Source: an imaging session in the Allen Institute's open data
# A motor cortex neuron that earns the water and stops as the tongue goes out

For 27 minutes, one neuron in the motor cortex of a thirsty mouse pulled a water spout toward the animal's mouth. It succeeded on 134 of 158 trials, which looks like mastery. Yet the activity it produced while the mouse rested beforehand would have done nearly as well, and it showed no lasting gain during trials.

What this session shows is how such a cell takes turns with the circuit around it. During a trial, its neighbours usually stir first. The cell then bursts while they dip. When the spout arrives and the tongue goes out, the neighbours jump and the cell stops. About a second later it sometimes starts again, when its firing no longer moves anything. That late, unpaid activity grew as the session went on, while the paid activity did not.

## The circuit and the task

The upper layers of motor cortex form a recurrent network that combines sensory and long-range input and feeds the deep layers, which send commands to the brainstem and spinal cord. A brain-computer interface bypasses that output and ties reward to one chosen cell, the conditioned neuron. In published work on this kind of task, mice raised that cell's activity about 2.2-fold within 40 trials, while most surrounding cells changed little (Daie and colleagues, 2026, preprint, PMC12991118).

Here a two-photon microscope followed 35 hand-picked cells, 58 times a second, 150 µm deep in primary motor cortex, which is about the top of layer 2/3. The mouse was a 14-week-old male carrying the gene-editing enzyme Cas9. The records give no edited gene, calcium indicator, cell type or count of earlier training days.

After about 100 seconds of recorded rest, the trials began. A tone opened each one, and the spout then advanced at a speed set by the conditioned neuron's brightness. Covering 7 mm within 10 seconds was a hit, and the next lick released water. The mouse collected 132 of its 134 rewards. After a hit, the rig waited at least three seconds and until the neuron had been quiet for a fifth of a second, then withdrew the spout for the next trial. The experimenter made the task harder three times, so that from trial 51 onward a reward required 2.4 times the original amount of signal.

Activity is given below as percent brightening above a cell's own baseline, an indirect measure of firing. A burst is an episode in which the conditioned neuron peaked above 60%. "Neighbours" are the other 34 cells, which lay within the same field about a millimetre wide.

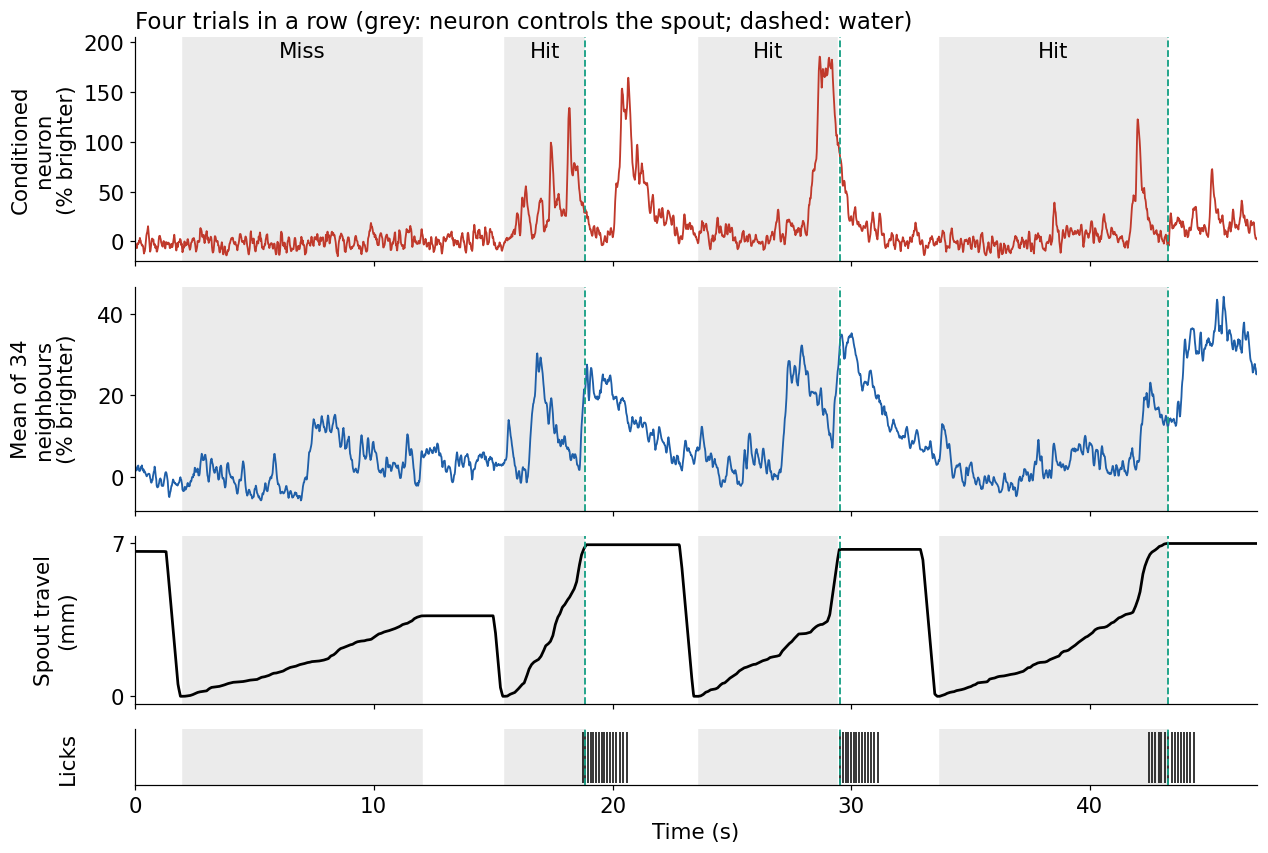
These four trials show the ingredients. The conditioned neuron (red) is quiet for long stretches and then bursts. It did so 211 times in the session, typically for one second and to a peak of 120%. Bursts occurred in 115 of the 134 hits and in only 2 of the 24 misses. The spout also creeps forward without them, because the level that started it moving lay within the cell's resting flicker. At the hardest setting, creep alone would have taken about 16 seconds, and half of all the drive came from outside bursts.

## The burst ends when the spout arrives

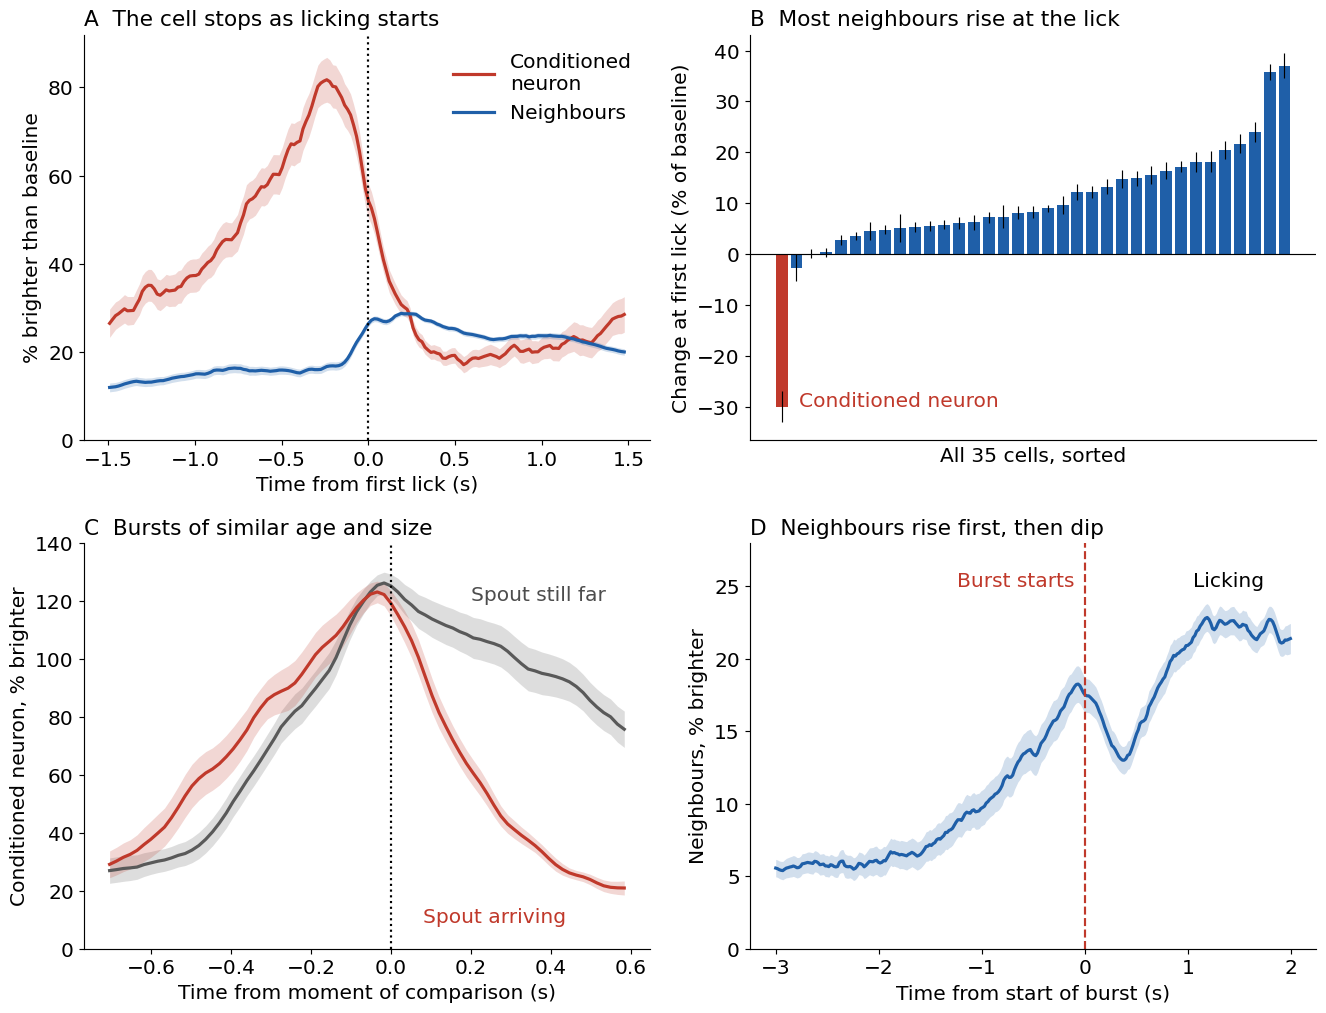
On average the conditioned neuron peaked at 82% a quarter of a second before the tongue first touched the spout. Half a second after contact it was down to 18% (panel A; shading is the standard error). It was the only one of the 35 cells to fall reliably at that moment (panel B).

A peak before the lick is built into the task, since the cell has to be active to deliver the spout. But nothing in the rules requires it to stop then. The fair comparison is between bursts of similar age and size that differ in where the spout happens to be (panel C). With the spout still more than 3 mm away, 41 bursts went from 124% to 99% over the next third of a second. With the spout inside its last 1.5 mm, 31 bursts went from 122% to 39%, a difference far beyond chance. The light faded with a time constant of about 0.2 seconds, so the firing behind it must have dropped at least that fast. Bursts between trials, with no spout approaching, also held up, going from 125% to 84% in 52 cases, although the few during rest faded faster, from 108% to 53%.

Water is not the trigger, because the fall begins before there is any. On 12 trials in which a burst was followed by premature licking, typically just one lick too soon, the cell had already dropped from about 85% to 38% just before the water came. Nor does licking as such keep the cell silent: 49 of its bursts began while the mouse was licking, nearly all after the water. The stop belongs to the transition, when the spout comes within reach and licking starts.

A plausible mechanism is a brief wave of inhibition at movement onset, since the neighbours begin to rise just as this cell begins to fall and could recruit local inhibitory cells. There is a precedent in whisker motor cortex, where layer 2/3 neurons hyperpolarize as whisking starts and about half reduce their firing (Neuron, 2016, PMC5196025). Inhibition was not measured here, and a withdrawal of excitation would look the same.

## The neighbours rise before the burst and dip during it

Bursts during trials seldom came out of a quiet circuit (panel D). Across 92 well-separated bursts, the neighbours climbed from 6% to 17%, starting about 1.3 seconds ahead and reaching halfway 0.7 seconds ahead. The climb appeared before 80% of these bursts and in 32 of the 34 neighbours. When the neighbours had just been in their most active fifth, the conditioned neuron started 24 bursts a minute. At other times it started fewer than 5. The contrast held whether the spout was near or far, although only about half of the neighbours' waves brought a burst. During misses the neighbours stayed low, averaging 6%.

The surprise comes next. As the conditioned neuron took off, its neighbours turned down, from 17% to about 13%, with the trough 0.36 seconds into the burst. Twenty-one neighbours fell reliably and none rose reliably. Similar waves without a burst ebbed only about a third as much. Stray light shared between cells cannot explain the dip, because it would push them in the same direction. Outside licking, the conditioned neuron's rapid fluctuations were also the least tied to the group of any cell's, with a correlation of 0.11 against about 0.3 for a typical cell. The value was the same during rest, so this independence predates the day's training.

One guess fits both the start and the end of the burst. A body movement or a rise in arousal excites the whole patch, and the conditioned neuron escapes local inhibition as that wave ebbs. The next wave, at the lick, shuts it off.

Two results limit that reading. The neighbours predicted bursts on held-out trials only modestly, scoring 0.67 where 0.5 is chance and 1 is perfect. The cell's own signal crept up alongside theirs, from 5% to 13%, and they added almost nothing once that brightening, the elapsed time and the spout's position were known, so they may merely share its input. Also, neither the climb nor the dip was reliable around the 17 bursts during rest, or around 25 bursts between trials that were clear of earlier licking. The dip could instead reflect the mouse holding still as the spout speeds up.

## Success came without a gain in activity

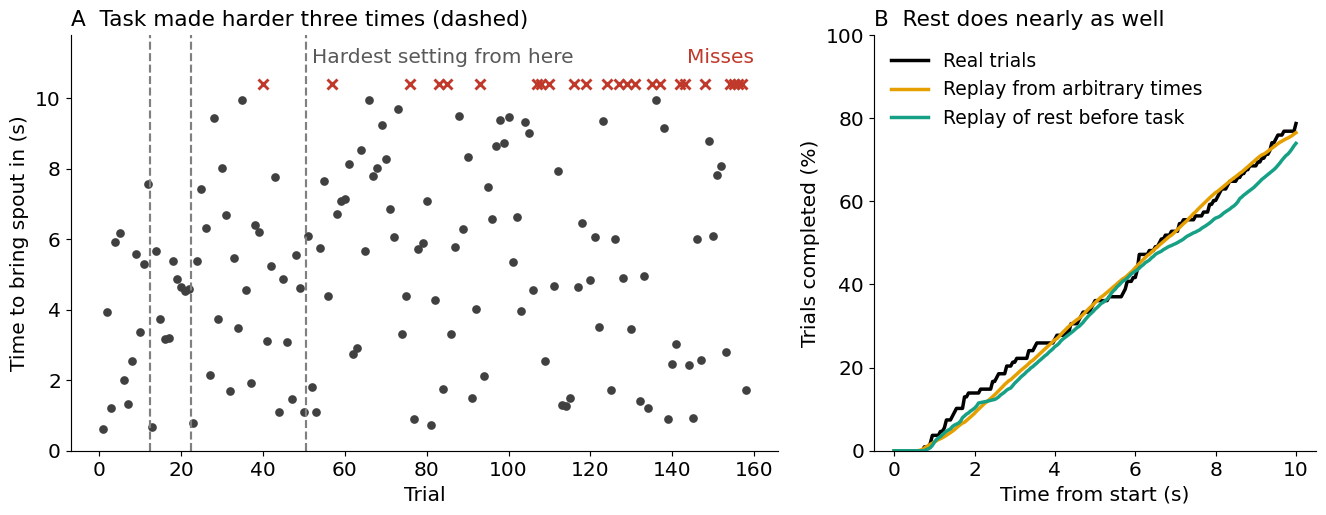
The mouse scored 49 hits in the first 50 trials, and 85 in the 108 trials at the hardest setting, or 79%. Replaying the cell's resting activity through that hardest rule gives 74% (panel B). Replaying its task activity from arbitrary starting moments gives 76%, the same as replaying it from the real tones. Starting at the tone thus gave the cell no clear advantage. The resting sample is short, however, and leaving out its last 12 seconds, which were busy, lowers the resting figure to 68%.

The cell's overall output hardly moved. Its mean activity was 21% at rest and 17%, 18% and 19% in successive nine-minute thirds of the task. That steadiness hid a shift, from 16% down to 12% within trials and from 18% up to 28% between them. Burst peaks stayed at about 120% throughout. Raising the difficulty brought no consistent answer: over the ten trials before and after each step, mean activity went from 16% to 15%, from 16% to 18%, and from 24% to 18%.

There was a hint of early improvement, from about 9 to 12 bursts per minute of waiting over the first 60 trials, but it rests on few bursts and did not last. By the final third the rate was 6.4. At the unchanged hardest setting, hits slid from 89% to 83% to 64% over three runs of 36 trials (panel A). Fading fluorescence was not the cause, since the cell's baseline brightened by about 6%, which favoured the mouse.

This differs from the published average, and one possible reason is weak pressure to learn. An already active cell and a creeping spout paid on most trials. Feedback was also uneven: the spout's command usually followed the cell within about 40 ms, but lagged by more than 0.2 seconds in a third of the bursts during trials. The late decline may reflect waning thirst, since licking shortened at the same time.

## Activity grew after the reward

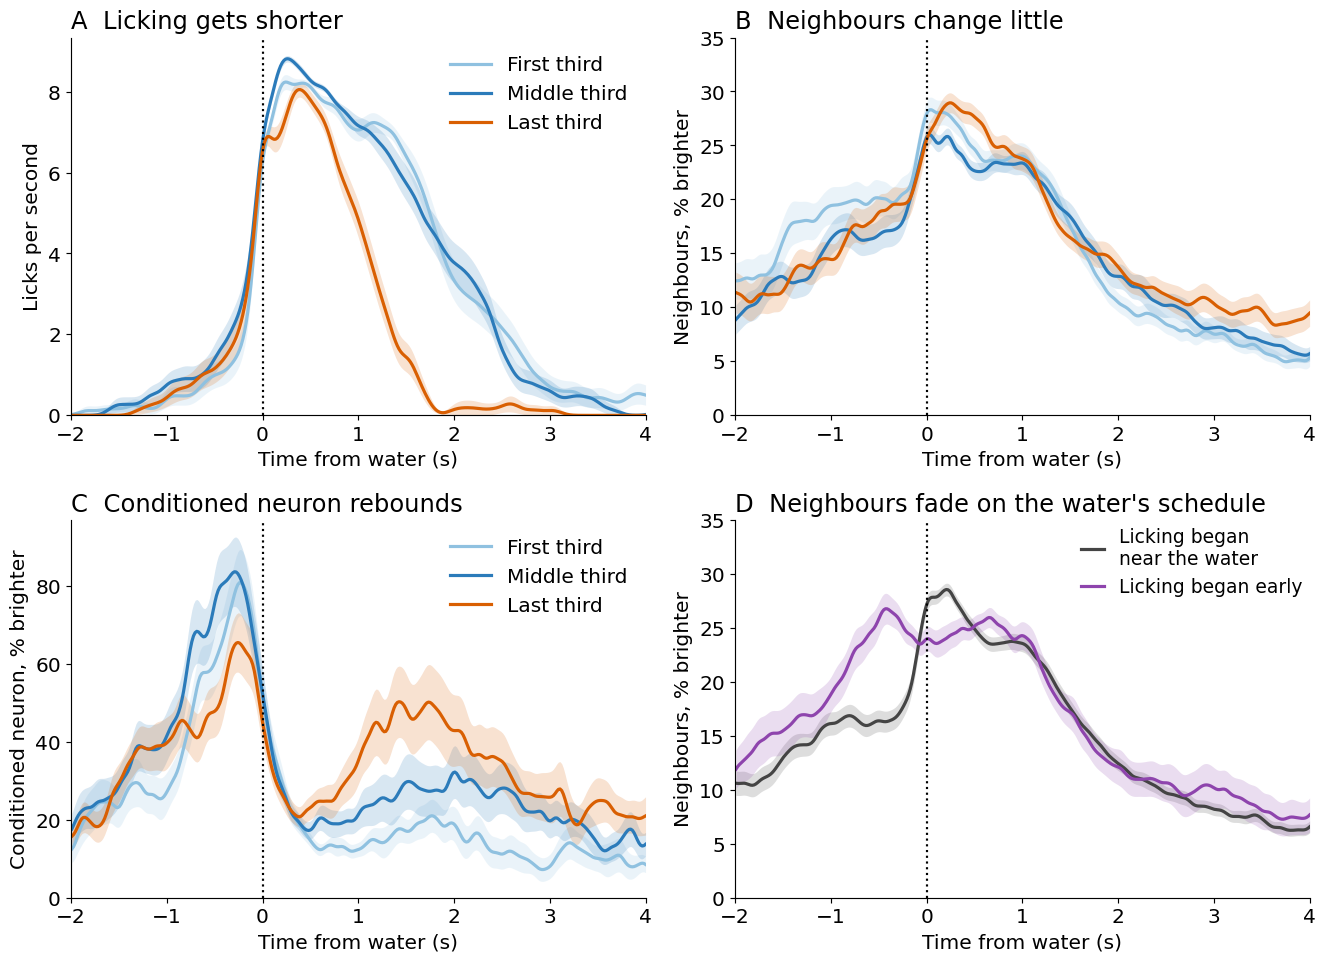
After being cut off, the conditioned neuron sometimes returned, with new bursts clustering about one second after the water. This rebound grew (panel C). Activity one to three seconds after water averaged 15%, 27% and 39% across the first, middle and last thirds of the rewards. No other cell gained half as much in that window. Activity in the second before water, which is the part that paid, showed no trend, at 58%, 68% and 51%.

The growth came from a minority of trials. Strong rebounds, averaging more than 50% over those two seconds, followed 1 of the first 44 rewards, 8 of the next 44 and 12 of the following 43. The trial-by-trial trend was accordingly modest (rank correlation 0.23, p = 0.009). It survived subtraction of the neighbours' shared signal, but was not reliable within the hardest setting alone (0.18, p = 0.10). The published work also noted raised activity in conditioned neurons after reward, though there it accompanied a gain during trials.

The obvious explanation is that the mouse stopped licking sooner and so released the cell. The data do not support it. Rebound size was unrelated to the length of the licking bout (correlation −0.05), and about seven in ten rebounds began before the last lick. One guess is that reward strengthened inputs to this cell without confining their effect to the useful moment. Another is that a sated mouse makes a new movement after drinking, which happens to drive the cell. One session cannot separate these.

## The cell's own recent firing predicts the next trial

The rebound was unpaid, but it foretold success. At the hardest setting, all 19 trials that followed a strong rebound were hits, against 72% of the 64 that followed other rewards. They took a median of 5.8 seconds rather than 8.1. Larger rebounds went with shorter next trials (rank correlation −0.45), more strongly than in any shifted pairing of the trials. This is not a by-product of the session's drift, because rebounds became commoner while hits became rarer.

The neighbours' activity after water had no such predictive power (−0.08), though their activity just before the tone had a little (−0.21). The previous outcome hardly mattered. Hits followed 78% of misses and 79% of hits, and trials after a miss were faster by an unreliable margin, 4.7 against 7.1 seconds.

The conditioned neuron seems to pass through active spells of its own that last several seconds. A strong rebound delayed the next tone by about 1.4 seconds while the rig waited for a moment of quiet. The cell was bursting again within two seconds of that tone on 58% of such trials, against 17% of the others. On 7 of the 19 it was already active when the tone sounded, but the link with speed held among trials that began quietly (−0.37). A slowly varying input or a lingering rise in excitability could carry this state across the pause.

## The neighbours rise with the first lick and fade after the water

At the first lick, 29 of the 34 neighbours brightened beyond chance. The rise began about 0.12 seconds before contact, early enough to accompany the tongue's launch. It averaged 11 percentage points and reached 36 and 37 in the two strongest cells. Nine cells rose by more than their share of the common signal, so the response is not all background glow.

The rise did not need water. On 30 trials the mouse began licking at least 0.4 seconds too early. The neighbours rose 11 points at the first lick and only 0.2 points more when water finally came. Sixteen bouts that earned nothing produced a rise of 13 points.

The end of the response, however, was timed by the water, or by the spout's halt just before it (panel D of the last figure). The neighbours stayed high for about a second after the drop and had fallen halfway by 1.6 seconds, whether or not licking had begun early. Counted from the first lick, that point came at 2.7 seconds on early trials and 1.7 on the rest. Their decline began at about the time the conditioned neuron tended to rebound.

How long the mouse went on licking made little difference (panels A and B). By the final third, it took 9 licks per reward instead of about 16, and its lick rate 1.2 to 2.2 seconds after water had fallen from 5.2 to 0.9 per second. The neighbours' activity in that window stayed at 15–16%. Measured against their later resting level, which had crept up, it fell by 28% while licking fell by 82%. The same cells responded most strongly early and late (correlation 0.89).

These cells probably follow a broader act, such as reaching for a drop and then swallowing it, more than each stroke of the tongue. That would fit the known prominence of movement signals in motor areas (Nature Neuroscience, 2025, PMC12779545), though a signal of the reward itself could also hold them up. The sensor counted only licks that touched the spout, so mouth movements may have continued unseen.

## The tone reaches the circuit but seldom launches the cell

The neighbours responded to the tone within about 50–70 ms and peaked at 150 ms, with an average rise of 4 points. Twenty-five of the 34 showed it, but only four exceeded their share of the common signal. One stood out with a rise of 18 points, and that cell also had the largest climb before the conditioned neuron's bursts, 32 points.

The response did not habituate, measuring 3.8, 3.2 and 4.1 points across thirds of the trials, and its size did not predict how long the trial would take. The silent expiry of a missed trial produced no abrupt response in the group. The short latency suggests a fast alerting or startle-related input, though the spout finished withdrawing only 0.2 seconds before the tone and may contribute.

The conditioned neuron had no comparable fast response. It brightened by about 8 points half a second after the tone, but part of that was recovery from the quiet the rig had demanded. A burst began within a second of the tone on only 24 of 157 trials, barely above the rate later in a trial. In the published account, learning reroutes preparatory activity, present before the trial starts, toward cells that drive the conditioned neuron. Here the start of a trial reached the surrounding cells dependably, and the conditioned neuron followed only weakly.

## How far this goes

All of this concerns one conditioned neuron in one mouse on one day. Each trace includes light from surrounding fibres, which inflates the counts of responding neighbours. Measured brain motion, sampled about once a second, explained under 2% of the variation in the conditioned neuron or the group, although small shifts became commoner late in the session. Body movement and pupil size were not examined, so movement and arousal remain the leading candidates for what drives the neighbours before a burst.

The firmest result is the abrupt handover at the lick, when the conditioned neuron stops and its neighbours rise. A neuron can appear to start for a reward and stop once it has earned it, while firing no more than it did before the task began.

